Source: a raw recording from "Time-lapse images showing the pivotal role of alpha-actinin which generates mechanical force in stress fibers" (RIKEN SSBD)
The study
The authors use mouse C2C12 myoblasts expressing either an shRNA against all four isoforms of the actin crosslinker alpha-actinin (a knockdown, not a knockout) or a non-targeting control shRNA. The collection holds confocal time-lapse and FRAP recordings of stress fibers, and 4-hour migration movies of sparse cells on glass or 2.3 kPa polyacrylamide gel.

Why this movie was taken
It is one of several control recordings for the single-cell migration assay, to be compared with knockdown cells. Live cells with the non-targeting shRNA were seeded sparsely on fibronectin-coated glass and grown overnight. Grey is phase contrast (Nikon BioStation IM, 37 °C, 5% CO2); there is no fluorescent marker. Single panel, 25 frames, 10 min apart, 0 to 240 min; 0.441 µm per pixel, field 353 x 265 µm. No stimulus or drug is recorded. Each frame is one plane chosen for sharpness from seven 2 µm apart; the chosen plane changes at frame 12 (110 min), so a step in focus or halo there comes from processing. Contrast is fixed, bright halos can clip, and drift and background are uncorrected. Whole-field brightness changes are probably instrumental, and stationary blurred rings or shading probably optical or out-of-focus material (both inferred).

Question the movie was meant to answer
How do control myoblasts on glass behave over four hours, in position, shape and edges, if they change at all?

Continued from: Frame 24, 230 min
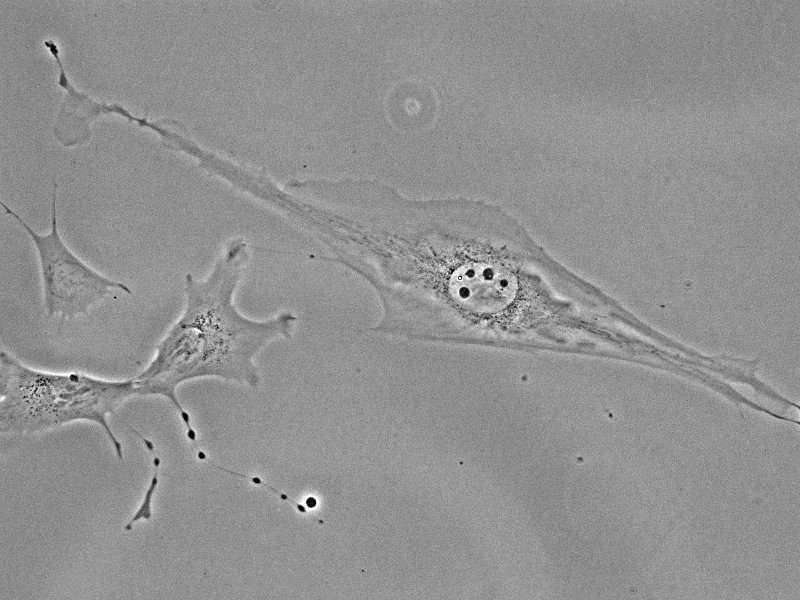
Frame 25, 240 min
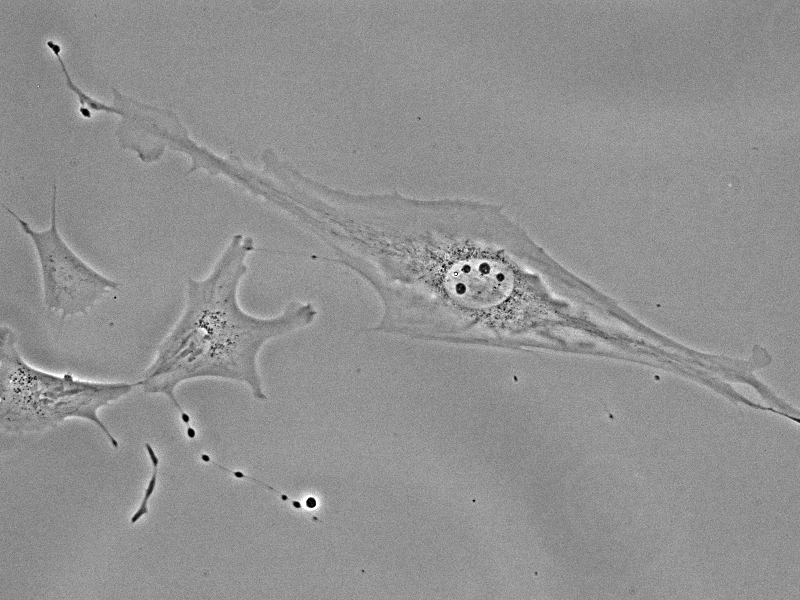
The daughters are still pulling apart by crawling forward and draining their rear links. Their granule clouds separate by roughly another 9 µm, and the left daughter contributes most of it, its granules drawing well ahead of its streaked nucleus. The right daughter's two right-hand corners advance about 7-11 µm, leaving deeper concave edges, which fits tension between newly gripping tips. Its upper tip now forks and meets a fine fiber from the spindle cell, faintly present earlier; real contact is likely but unproven.

The right daughter's beaded arm shows a gap, so it may have broken. The old beaded strand has condensed into an isolated rod, apparently cut off. The sister neck narrows to a point, yet abscission remains unresolved. The severed fragment stays spread.

In the spindle cell, the flank sheet's crest barely falls back (about 2 µm) while its left end advances about 15 µm; the tip lobe collapses to a knot as sheets open behind it. Its nucleus shifts about 3 µm. Over four hours, this interphase cell remodelled its edges constantly while its nucleus covered about 26 µm, a slow pace beside that of the new daughters.

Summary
Control myoblasts crawl by pushing actin-driven sheets outward, anchoring them to fibronectin and pulling in other ends by myosin contraction. These mechanisms are known from other work; phase contrast shows only their outcome.

From 0 to 120 min, both cells repeatedly raised and lost sheets at competing ends. The spindle cell stayed in interphase throughout. Its nucleus moved about 26 µm toward its upper left arm: about 18 µm by 130 min, a near stall until 200, then another 7 µm, while sheets kept switching sites.

The triangular cell was probably entering mitosis by 130-150 min. The two bars at 160 min were probably uncongressed chromosomes; a likely metaphase plate and strong rounding followed at 170, and a furrow at 180. Daughters respread by 190 and built opposing fronts. From 200 to 240 min their granule clouds separated from about 39 to 82 µm, running ahead of the nuclei, as trailing arms drained, beaded and sometimes broke. A narrow junction persisted, so abscission was not shown.

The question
The movie answers partly. Control cells do change: edges turned over within every 10 min interval, while interphase displacement was slow and weakly directed. Comparing 0, 100, 130, 200 and 240 min shows the spindle cell's uneven shift and changing sheets; debris that stays fixed rules out stage drift as the cause. The second cell's nucleus shifted about 12 µm by 100 min and another 12 µm by 130, then the cell rounded (160-170), divided (180), and its daughters spread and moved apart (190-240).

Two starting cells, one dividing and both partly leaving view, cannot define typical control speed; in two other control recordings, nuclei moved from under 10 to about 50 µm in four hours. This movie has no actin or adhesion marker and no knockdown cells, so it cannot show what alpha-actinin contributes.

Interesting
1. An arm severed around division stayed spread and changed its edges through 240 min. Adhesion and protrusion apparently persist without a nucleus, as enucleated cells elsewhere can still polarize and migrate on flat surfaces (PMC7500557). Persistence is clear; lack of a nucleus is very likely. Test with DNA and membrane labels, Lifeact and longer imaging.

2. The parent kept anchored arms while rounding, and its furrow lay roughly along their line. Spindles elsewhere usually point toward retraction fibers (PMC12193269) or toward the edges that retract during rounding (PMC4910015); here the left flank had just retracted, so that edge may have set the axis. Confidence is moderate, with one event and a possibly tilted spindle. Test with tubulin and histone markers on patterned fibronectin, cutting fibers by laser.

3. In 40 min each daughter's granules moved over 20 µm but its nucleus only roughly 12-14 µm, so organelles took the front side of each nucleus. Even the nuclei outpaced the spindle cell's nucleus (10 µm in its best 40 min). Mitosis may reset competing ends into one front each. The granule shift is clear; the cause is a guess, since sister repulsion or recoil could contribute. Test by tracking many divisions with Golgi, centrosome, Rac and paxillin markers, with or without removing one sister.

